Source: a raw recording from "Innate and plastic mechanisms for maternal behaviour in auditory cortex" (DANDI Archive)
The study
Mouse pups away from the nest emit ultrasonic distress calls, and virgin females can learn to retrieve them while co-housed with a mother and litter. The authors imaged calcium in excitatory or inhibitory neurons of female auditory cortex during pure tones, pup calls and calls morphed in tempo, to ask how much call sensitivity is innate and how experience and oxytocin shape it.

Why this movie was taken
NV119 (C57BL/6) is a pup-naive virgin never co-housed with pups, a control for hearing calls under the microscope on three consecutive days; this is day 1. Pure tones in half-octave steps were played, but sound times are not stored. In vivo two-photon imaging of a calcium indicator (type not recorded) in excitatory neurons; a cell brightens as calcium rises with firing. One grey panel, about 0.26 s per frame, 232 frames, 0 to 59.14 s of the clip, cut from raw frames 310-543 of 1450. Centred running mean of 3 frames (0.8 s) and 0.9 px smoothing blur fast changes; fixed contrast, gamma 0.85, enlarged 1.5-fold. No motion or bleaching correction; scale not recorded; the picture may be rotated or mirrored.

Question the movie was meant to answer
Which excitatory cells, if any, change brightness while tones are played, when, and for how long?

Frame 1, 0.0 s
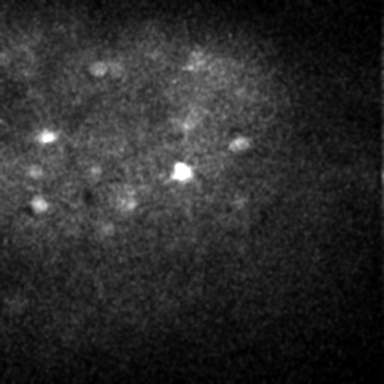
Excitatory neurons in the auditory cortex of a pup-naive virgin mouse are being watched while pure tones are played. In auditory cortex generally, tone-driven input from the thalamus and from neighbouring cortical cells depolarises neurons tuned near that frequency, while local inhibition quickly limits their firing. Each spike opens voltage-gated calcium channels, so the indicator in the cell body brightens within a fraction of a second and fades more slowly as calcium is pumped out and buffered. The tones test which cells respond before this female has any experience of pups; with sound times missing, a brightening cannot be tied to a particular tone.

At the start, only about a dozen cell bodies stand out from a diffuse haze, probably neuropil: indicator in dendrites and axons too fine to resolve. Two somata are far brighter than the rest, and the brightest, in the middle of the labelled region, has short stubs that are probably the bases of dendrites. Others, including the rounded pair and the cells flanking the second bright soma, are much dimmer. One frame cannot separate recent firing from heavy indicator expression or poor calcium control, so the bright cells are not yet shown to be active. Falling brightness afterwards would favour firing; a constant level would favour expression or chronically high calcium.

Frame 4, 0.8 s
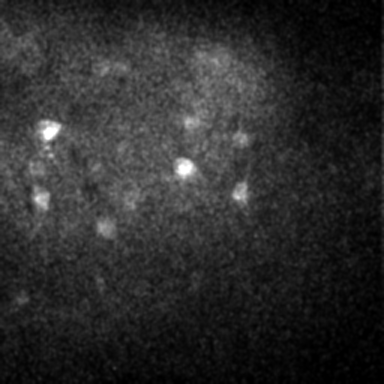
The brain probably shifted beneath the objective, carrying a slightly different depth of cortex into focus; this interval gives no clear evidence of tone-driven firing. Mostly between 0.3 and 0.5 s, cells across the region moved a short way in the same direction and their outlines changed together. The second bright soma turned from a flat patch into a larger triangular profile with beads beside it, probably a dendrite cut in cross-section. A soma with a thin process emerged below the cell at the right edge of the labelled region, while that cell, the rounded pair and the brightest soma's dendritic stubs faded.

Calcium entry can brighten a neuron this fast, but cannot displace cells or reshape somata. Movement of the animal, such as a postural adjustment, is a plausible cause, though real firing could be hidden within the shift. My earlier test needs correcting: falling brightness favours firing only if the cell's outline stays the same.

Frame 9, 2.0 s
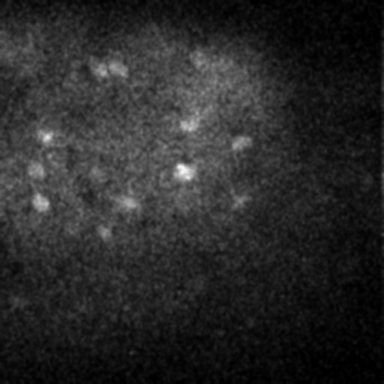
The cortex keeps sliding sideways until about 1.3 s, by then displaced roughly half a soma's width, and only afterwards moves back toward its starting position and probably its starting depth. The earlier changes largely reverse: the rounded pair returns as two distinct somata and the cell at the right edge of the labelled region broadens again, while the soma below it shrinks from a plump body to a thin, branching remnant, probably its edge or dendrite bases. Elastic recovery of the tissue after a movement would fit the return.

The second bright soma fades over about a second, which alone could pass for calcium being cleared after firing. However, its profile shrinks and its beads disappear with it, so loss of focus explains this better. The brightest soma also dims and becomes lobed, so its decline is no cleaner evidence of earlier firing. No cell yet shows a brightening separable from this motion, though a small tone response could be hidden beneath it.

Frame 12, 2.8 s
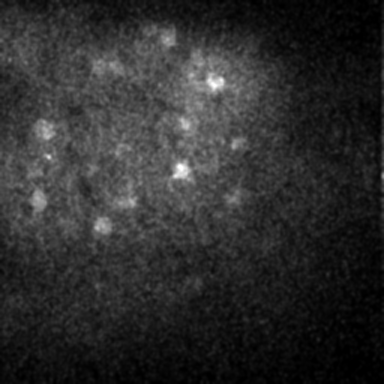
The cortex has probably left its starting depth again, so my account of a simple elastic recovery was too simple. The rounded pair, which had just returned, fades mostly after 2.3 s, the cell at the right edge shrinks, and another soma near the upper border of the labelled region emerges. The soma below the central group swells into a full round profile as all the cells drift slightly together.

The most striking newcomer is a soma beyond the small cell neighbouring the brightest one: indistinguishable at 2.0 s, it is bright at 2.3 s and equally bright at 2.8 s. Its rim around a darker centre suggests cytoplasmic indicator largely excluded from the nucleus. An abrupt onset followed by persistence would suit a burst of spikes, but each image averages about 0.8 s, so an unchanging glow this short could come from a single exposure and says nothing about calcium clearance. The right-edge cells were already changing by 2.3 s, so a bright soma passing through focus fits better. Fading with an unchanged outline and stable neighbours would favour firing.

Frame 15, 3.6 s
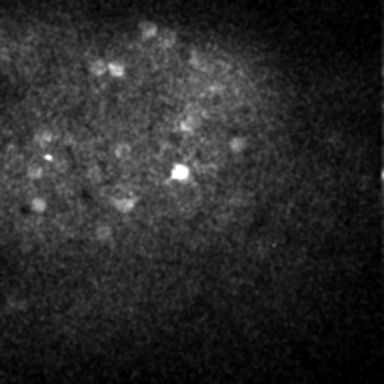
The cortex has probably moved back toward its starting depth, mostly between 2.8 and 3.1 s, and this all but rules out the strongest earlier candidate for firing. The soma beyond the small cell neighbouring the brightest one fades sharply by 3.1 s and is only a faint smear by 3.6 s. Its steady glow lasted just as long as each image's averaging window, so it was probably bright in a single exposure of about a quarter-second. Calcium could rise that fast but could hardly clear so fast after a burst; its rim breaks up and its neighbours change with it, as a soma passing through focus would.

The rounded pair returns, the brightest soma regains its dendritic stubs, and the right-edge cell rounds up as the soma below it disappears. The full profile below the central group fades too, while two faint somata stand out beyond the upper border. The brightest soma now saturates the display, so an added calcium rise could go unseen. This second return suggests repeated, reversible displacement, perhaps from posture or breathing effort, rather than a lasting slip of the tissue.

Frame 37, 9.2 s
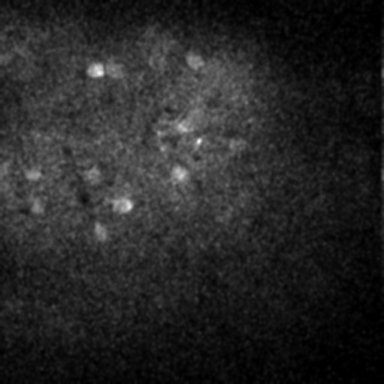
One neuron of the rounded pair gives the clearest evidence of firing so far. It was the dimmer member at 3.6 s, climbs from 4.1 s, saturates the display by 4.6 s, stays there until about 6 s and then declines over several seconds, still about twice its earlier brightness at 9.2 s. Its outline stays round while its touching partner does not brighten with it, which focus alone would hardly produce. A burst, perhaps followed by further spikes, would let calcium in faster than pumps and buffers clear it. Whether a tone drove it cannot be known.

The soma below the central group probably fires too: it doubles in brightness between 6.4 and 7.2 s as an upright process and a long horizontal one light up beside it, mostly fading by 8.2 s. Nearby somata keep their place and brightness, so spikes carrying calcium into the processes explain this better than a change of depth.

The brightest soma falls to about half between 6.9 and 9.2 s while its neighbours hold steady, so it is probably clearing calcium. The second bright soma's last trace vanishes and the upper-border soma sharpens slowly, as the cortex settles by only a small fraction of a soma's width.

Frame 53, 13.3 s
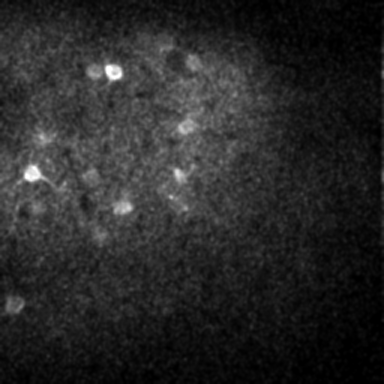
Several separated neurons light up together between 12.8 and 13.3 s, more likely a brief shared burst of firing than a change of depth. The formerly dimmer member of the rounded pair saturates around a darker nucleus, a cell near one edge of the labelled region saturates and shows long dendrites, a soma above it emerges, and a ring-shaped one appears well below. Shared input, perhaps a tone, could recruit such scattered cells, with spikes carrying calcium into dendrites. The tissue shifts by only about a tenth of a soma's width, and the steady somata that dimmed when the cortex moved at 0.8 s barely change here. A small refocusing may still help reveal the soma above the edge cell, the beads below the brightest soma and the dark gap beside the upper-border soma.

The pair's other member does not simply swap with it: it had been fading smoothly for seconds, as calcium clearance would predict, and only its last dimming coincides with its partner's rise.

Before this, the brightest soma rebrightens within about half a second of 10.0 s, mainly along one side, then fades over about two seconds amid steadier neighbours. Firing is plausible, though an overlapping process could explain the lopsided glow.

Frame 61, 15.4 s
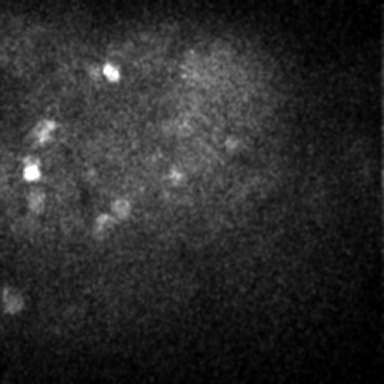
Several neurons keep high calcium here, until the cortex moves at the end. The bright member of the rounded pair fills in over its dark nucleus by 14.1 s and remains saturated, while its partner stays dim. The edge cell saturates by 13.6 s with several dendrites lit, and its soma holds after the dendrites fade. Sustained or repeated spiking would fit, with slow clearance keeping calcium high, but saturation hides further rises or early decay.

Between 13.6 and 14.3 s the right-edge cell brightens severalfold and a small ring-shaped cell appears near the middle; the right-edge cell shows a thin process, probably a dendrite, by 14.6 s, and both fade by 15.1 s. Brief firing is the simpler reading, because steady neighbouring somata hold their brightness, although the tissue drifts by up to about a fifth of a soma's width and some refocusing is possible.

From 15.1 to 15.4 s movement is clear: steady somata fade together, the soma above the edge cell broadens into an irregular profile, the soma below the central group emerges beside its neighbour, and the low ring-shaped soma blurs.

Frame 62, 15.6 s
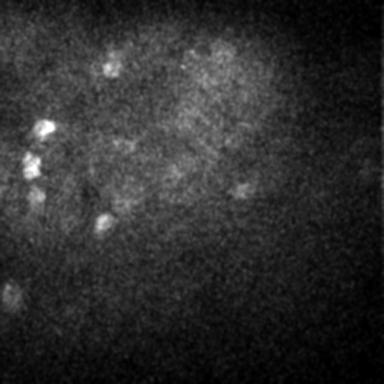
The cortex jumps at least partly to another depth, displacing its cells by about a third of a soma's width within this quarter-second, and cells change in opposite directions as it moves. The bright member of the rounded pair falls from saturation to a grainy, moderate glow, and the cell beside the soma below the central group dissolves into haze. Meanwhile that soma becomes rounder and brighter, the soma above the edge cell condenses into a compact, saturated body, and a new soma appears toward the opposite margin, below the right-edge cell.

The pair member's drop is probably too fast for calcium clearance alone, especially with frame averaging slowing apparent changes, and it falls along with cells that had been steady. Losing focus in this way says nothing against its earlier calcium rise. The edge cell stays bright but turns into a lobed, elongated profile, possibly with an overlapping neighbour. The soma above the edge cell could be firing, but it also shone at 0.8 s, when the cortex was displaced, so refocusing is simpler.

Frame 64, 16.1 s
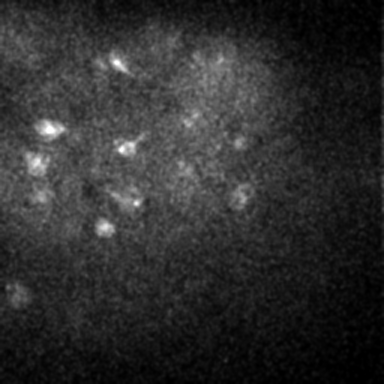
The cortex is still moving through the focal plane, shifting its cells by another third of a soma's width by 15.9 s and then starting back. Cells on opposite sides of the labelled region reshape together: the edge cell spreads into a dimmer, broader body, the soma above it extends to a point, and the one toward the opposite margin turns from a patch into an irregular ring. The grainy soma, probably the pair member, becomes a bright, tapering spindle, which looks like another part of that cell or a neighbour at a different depth.

The best firing candidate is a soma in the central group, barely visible at 15.6 s. By 15.9 s it shows a rounded outline and a thin process, probably a dendrite; by 16.1 s it is brighter with much the same shape. Spike-driven calcium entry could explain this, but frame averaging would also make sudden refocusing look gradual. A bead and short process sharpening nearby favour refocusing.

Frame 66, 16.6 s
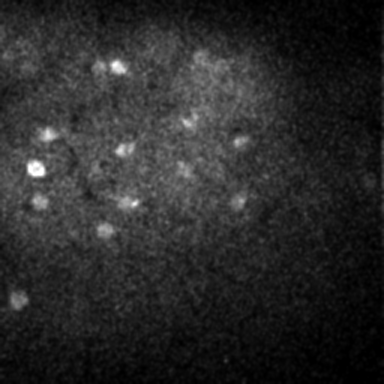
The cortex is probably moving back toward the depth it held before the jump, with tissue displacement again explaining more than firing. Cells drift together by a fraction of a soma's width. The spindle rounds up into a bright soma by 16.4 s, and its dim partner reappears as a distinct body by 16.6 s. This supports the spindle being the upper or lower part of the same pair member, perhaps with a dendrite base, and its earlier drop being loss of focus rather than calcium clearance.

The central-group candidate now fails the outline test: its process thins and disappears by 16.6 s as the soma dims and splits into lobes, so I ranked it too highly. The soma above the edge cell shrinks and fades too.

The edge cell contracts into a ring around its probable nucleus by 16.4 s, then saturates by 16.6 s. Refocusing through its middle explains the ring; the later brightening could include spike-driven calcium, but its shape was still tightening.

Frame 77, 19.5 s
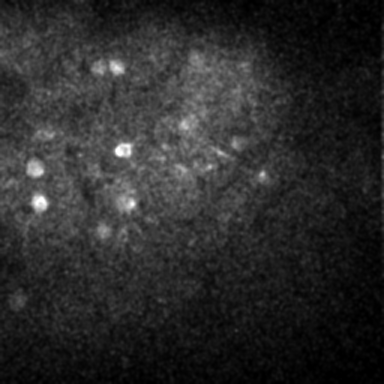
Two neurons probably fire here, around a second, smaller movement of the cortex. The movement comes near 17.7-18.2 s, about a tenth to a fifth of a soma's width, and briefly dims several steady somata. The central-group candidate from 16.1 s, lying below the rounded pair, fades until 17.9 s, then shines around its probable nucleus by 18.4 s, peaks near 18.9 s and is slightly dimmer at 19.5 s. A burst of spikes, with calcium entering faster than it is cleared, would fit. However, it starts to rise as the tissue moves and its outline broadens, so focus probably contributes.

The neuron just below the edge cell is a cleaner candidate: still dim at 18.4 s, it brightens by 18.9 s and further by 19.5 s, keeping a rounded outline. The edge cell, patchily saturated until about 17.7 s, declines steadily while staying round, as calcium clearance would predict, and the brighter pair member falls slowly too; this strengthens the case that both had fired. Dendrite-like processes and a bead emerging toward the opposite margin by 18.9 s still warn of some refocusing.

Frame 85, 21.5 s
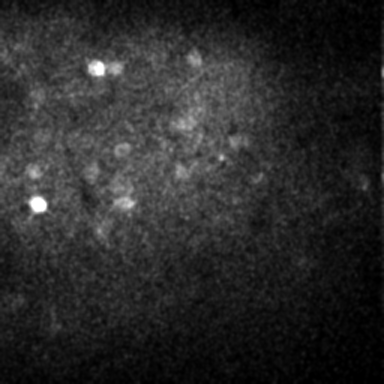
Three neurons change their calcium here, while the cortex settles by less than about a tenth of a soma's width. The soma below the rounded pair gives a good decay: still bright at 19.7 s, it has dimmed by 20.2 s and keeps fading to a faint ring by 21.5 s. A ring around the probable nucleus at both ends suggests similar sections through the same cell, so calcium clearance after a burst explains its fall better than focus alone. This strengthens its case for having fired.

The neuron below the edge cell keeps rising and saturates by 20.2 s, with short processes at its base, then stays so. Continued spiking would fit, and the edge cell's further fading fits clearance.

In the pair, the member that fired at 4.6 s brightens about threefold and saturates between 20.7 and 21.2 s, staying round, while its touching partner only continues a slow decline. No shift of the tissue accompanies this, so a second burst is the best reading. Beads, fine processes and a low triangular soma light up from 19.7 s and are mostly lost by 21.2 s; these could be calcium in thin dendrites and axons, or fine structures drifting through focus as the tissue settles.

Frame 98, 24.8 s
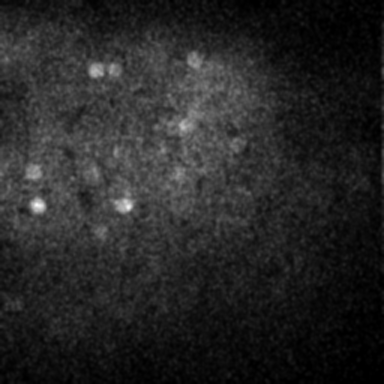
Two neurons clear calcium after firing, with the tissue nearly still. The neuron below the edge cell remains saturated to about 22.8 s, then dims stepwise to a moderate glow by 24.8 s. It stays round and in place, and the edge cell just above does not fade with it. Pumps and buffers lowering calcium once spiking slows would fit, and this strengthens the case that its earlier rise was real. Saturation may hide when the decline began.

The bright pair member drops mostly between 21.5 and 22.5 s, then fades more slowly. Its partner does not brighten in exchange, so a burst and clearance in one cell explains the episode. Its faster fall than at 4.6-9.2 s may mean fewer or less prolonged spikes.

The ring-shaped soma below the pair is lost in the haze by 22.5 s and partly returns at 23.8 s, close to the limit of what can be seen. The soma just inward of the right-edge cell sharpens into a bright ring by 22.5 s, is brightest near 23.3 s and then dims; with steady neighbours, a small burst is plausible, though beads appearing nearby leave some refocusing possible.

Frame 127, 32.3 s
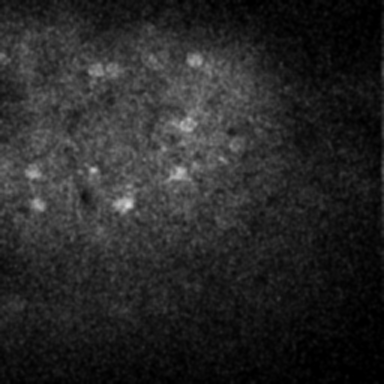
Calcium is still falling in neurons that fired earlier, while two other cells probably fire briefly together. The neuron below the edge cell dims further with its place and roundness largely kept, mostly before 28.7 s, then fluctuates at a lower level. The brighter pair member also fades until it nearly matches its partner. Pumping and buffering of calcium as spiking slows would fit both, since steady cells in between do not dim.

The soma just inward of the right-edge cell doubles in brightness by 28.4 s and largely falls back within about a second. A soma beyond the upper border rises about half a second later and fades over a second or two, as a short process beside the upper-border soma and a bead near the right-edge cell light up. The tissue does not visibly move, so shared input driving a few scattered cells and fine processes is more likely than refocusing.

A compact spot at 26.1 s and a short process at 31.0 s also light up amid steady somata, possibly local calcium entry in dendrites. By 32.3 s the soma that was brightest at the start, dim since the large movement at 15-16 s, is brightening again, now as a triangle with processes; renewed spiking is the likely cause, as its neighbours keep their brightness.

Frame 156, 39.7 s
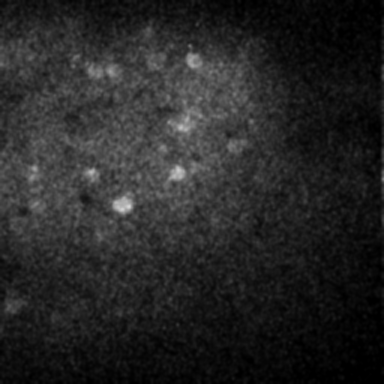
Several neurons fire within about a second of one another, starting with the soma just inward of the right-edge cell. A dim ring at 32.3 s, it saturates by 33.5 s around a slightly dimmer centre, probably its nucleus, and has lost half of the rise by 34.3 s. The triangular soma below it, brightest in the opening seconds, follows near 33.8 s with a dendrite-like process, and a compact bead below it lights up. The soma beyond the upper border rises from 34.0 s, peaks near 35.3 s and decays over about four seconds. Shared input or local excitation could link them.

The tissue moves by less than a tenth of a soma's width, and most other cells hold steady. The upper-border soma blurs somewhat beside a bright short process, so a slight refocusing may add, but the several-second decays fit calcium clearance.

The triangular soma fades by 37.6 s, then brightens again with its process at 38.4 s amid steady neighbours, as spikes carrying calcium into the dendrite would produce. The low ring-shaped soma rises alone at 37.4 s and fades over two to three seconds, probably another burst. The neuron below the left edge cell fades further, consistent with clearance.

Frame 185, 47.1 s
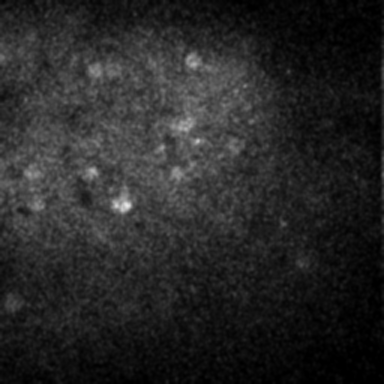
The left edge cell probably fires again, this time without its neighbours. A pair of faint patches at 39.7 s, it is a bright, solid soma with a tapering, dendrite-like process by 42.2 s and about three times its earlier brightness near 42.7 s. The process is lost by 43.5 s, but the soma stays raised, fading through 45.8 s to a dim patch by 47.1 s. Calcium entry during a burst, followed by clearance over several seconds, would fit. The neuron just below stays dim, the rounded pair changes little and the tissue does not shift, so a movement is a poor explanation. Its process reaches out as one did at 13.3 s, which suggests the same dendrite fills with calcium in both bursts.

The triangular soma dims and loses its process, mostly by 43.5 s, consistent with clearance after its second burst.

Near 47 s a bead brightens beside a dark gap, the steady soma above the one below the central group gains a stub, probably a dendrite base, and a faint soma appears far beyond the bright region. Cells move by only about a tenth of a soma's width, so local calcium signals are possible, with slight refocusing an alternative.

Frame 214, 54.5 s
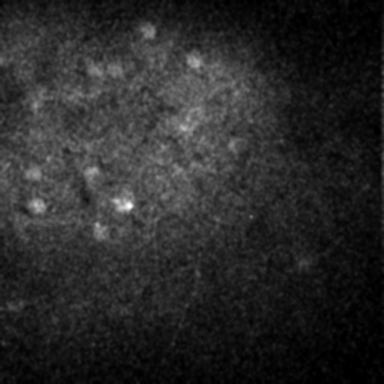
The soma beyond the upper border fires again, and this time stays active. Absent at 48.4 s, it is bright by 49.7 s, dips by about 51.5 s, rises a second time by 53.5 s and is still present at 54.5 s, while the upper-border soma and rounded pair keep their outlines. It lit up twice before, at 28.9 and 35.3 s, with the tissue equally still, so repeated or sustained spiking fits better than drift into focus.

The neuron just below the left edge cell probably fires weakly. It stays dim through 52.0 s, is clearly brighter by 53.3 s and remains raised at 54.5 s, round and in place, while the edge cell just above does not rise with it. The rise is far smaller than its burst near 20 s.

By 54.5 s the soma below the central group, faint since about 48.4 s, begins to brighten together with a long, thin horizontal process, the one that lit up with this cell at 7.4 s. Its return in the same place makes spike-driven calcium in a fixed dendrite or axon likely. Other fine processes appear beneath the rounded pair at the same time, and the low ring-shaped soma fades, perhaps clearing calcium.

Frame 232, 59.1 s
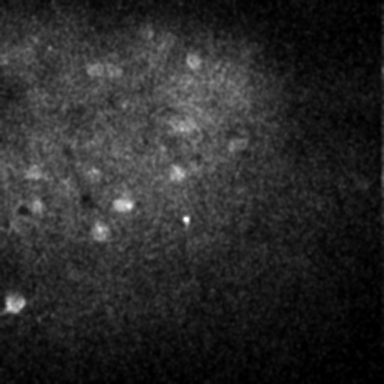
Two neurons fire together in the strongest event of the later recording. The triangular soma, indistinct at 54.5 s, is bright with a tapering dendrite by 55.3 s and saturated with several dendrites by 56.1 s. The soma below the central group brightens about fourfold in parallel, peaking near 56.3 s, with its upright process and the long horizontal one lit from about 55.0 to 56.6 s. Both somata then dim, the triangular one over about three seconds, their processes mostly gone by 57.6 s. Most other cells hold steady and the tissue does not move, so spikes carrying calcium into somata and processes, followed by clearance, explain this best. Shared input is likely; a connection between the two is possible, but averaging hides which came first.

The neuron below the left edge cell is dim again by 55.3 s, a faster fall than after its strong burst, which fits a small burst or a slight focus change.

The bead that lit up at 34.3 s shines again from 58.1 s, and the low ring-shaped soma, faint until 58.4 s, is suddenly bright at 59.1 s. Firing is the likelier cause in still tissue, but the clip ends before the soma's decay can test this.

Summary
Excitatory neurons of auditory cortex receive thalamic and cortical input. Their spikes admit calcium, which brightens the indicator until pumps and buffers lower it. In this pup-naive virgin, activity was sparse and staggered, as expected where sounds drive high firing in under 5% of neurons at any instant (awake rats, PMC2214813). The cortex moved markedly through focus at 0.3-3.1 and 15.1-16.9 s, slightly near 13-15 and 18 s, and stayed nearly still from about 22 s. One member of the rounded pair fired from 4.1 s, with calcium raised past 9.2 s, and again at 21 s. Its partner and the left edge cell, dendrites included, rose together at 13.1 s and declined over about eight seconds. A soma below the pair rose around 18.4 s and faded by 21.5 s. The neuron below the left edge cell rose from 18.9 s, was saturated from 20.2 to 22.8 s, then declined over many seconds. The soma inward of the right-edge cell rose at 28.4 and 33.5 s, and the one beyond the upper border at 28.9, 35.3 and 49.7 s. The soma brightest at the start, triangular later, fired again at 34.3, 38.4 and 56 s, the last time with the soma below the central group. The left edge cell fired again at 42.7 s. No rise was shared by the whole population, but small groups rose within about a second near 13, 28, 34 and 55 s.

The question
Partly. About ten cells changed brightness in ways best explained by firing. The strongest cases are the first pair member (4.1-12 and 20.7-23 s), the neuron below the left edge cell (18.9-25 s and beyond), the inward soma (33-34.5 s), the triangular soma (33.8-37, 37.9-39 and 54.8-59 s), the left edge cell (42-46 s) and the soma beyond the upper border (34-39 and 49-56 s): each rose in nearly still tissue while steady neighbours held. The pair's partner and left edge cell at 13.1 s are nearly as good. The soma below the pair (18.2-21.5 s) is weaker, because it began to rise as the cortex moved. Half-falls took about one to five seconds; saturation hides true peaks. Cells in the 16.1 s frame had reshaped together and show why brightening alone is insufficient, and the soma bright at 2.3-2.8 s was probably one exposure of tissue passing through focus. Somata are wide enough that a few microns of depth change them little (PMC7318612), so small shifts matter more for beads and thin processes. Without sound times, the movie cannot show that any change was tone-evoked, nor that quiet cells were unresponsive: population imaging often misses over 90% of single spikes (visual cortex, PMC8060029). It cannot test pup-call sensitivity.

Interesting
1. The soma brightest at 0.0 s faded to a fraction of that by 25 s, then reached saturation again at 56 s with several dendrites lit. The background hardly dimmed, so bleaching does not explain the fall; the cell probably began with high calcium from firing and later fired again. Moderate confidence, since depth contributed at 15-16 s. A calcium-independent marker would settle it.

2. The soma below the central group lit up with the same upright and horizontal processes at 7.4 and 55.5 s, the second time alongside the triangular soma. Spikes may invade the same dendrites or axon each time, or dendritic calcium events may accompany bursts, and the two cells may share input. Fairly confident that calcium rose, low on mechanism. Faster imaging with simultaneous electrical recording could establish the order.

3. The cortex moved by over half a soma's width and returned, at 0.3-3.1 and 15.1-16.9 s, more than in three other control recordings, two from this mouse. Postural or sound-startled movements could cause this, and movement itself changes auditory cortical firing, usually reducing it on average but differently from cell to cell (PMC6751373, PMC10499203). I am sure of displacement, unsure of its cause. Video of the animal, sound timestamps and silent trials, with focus tracking, would test it.

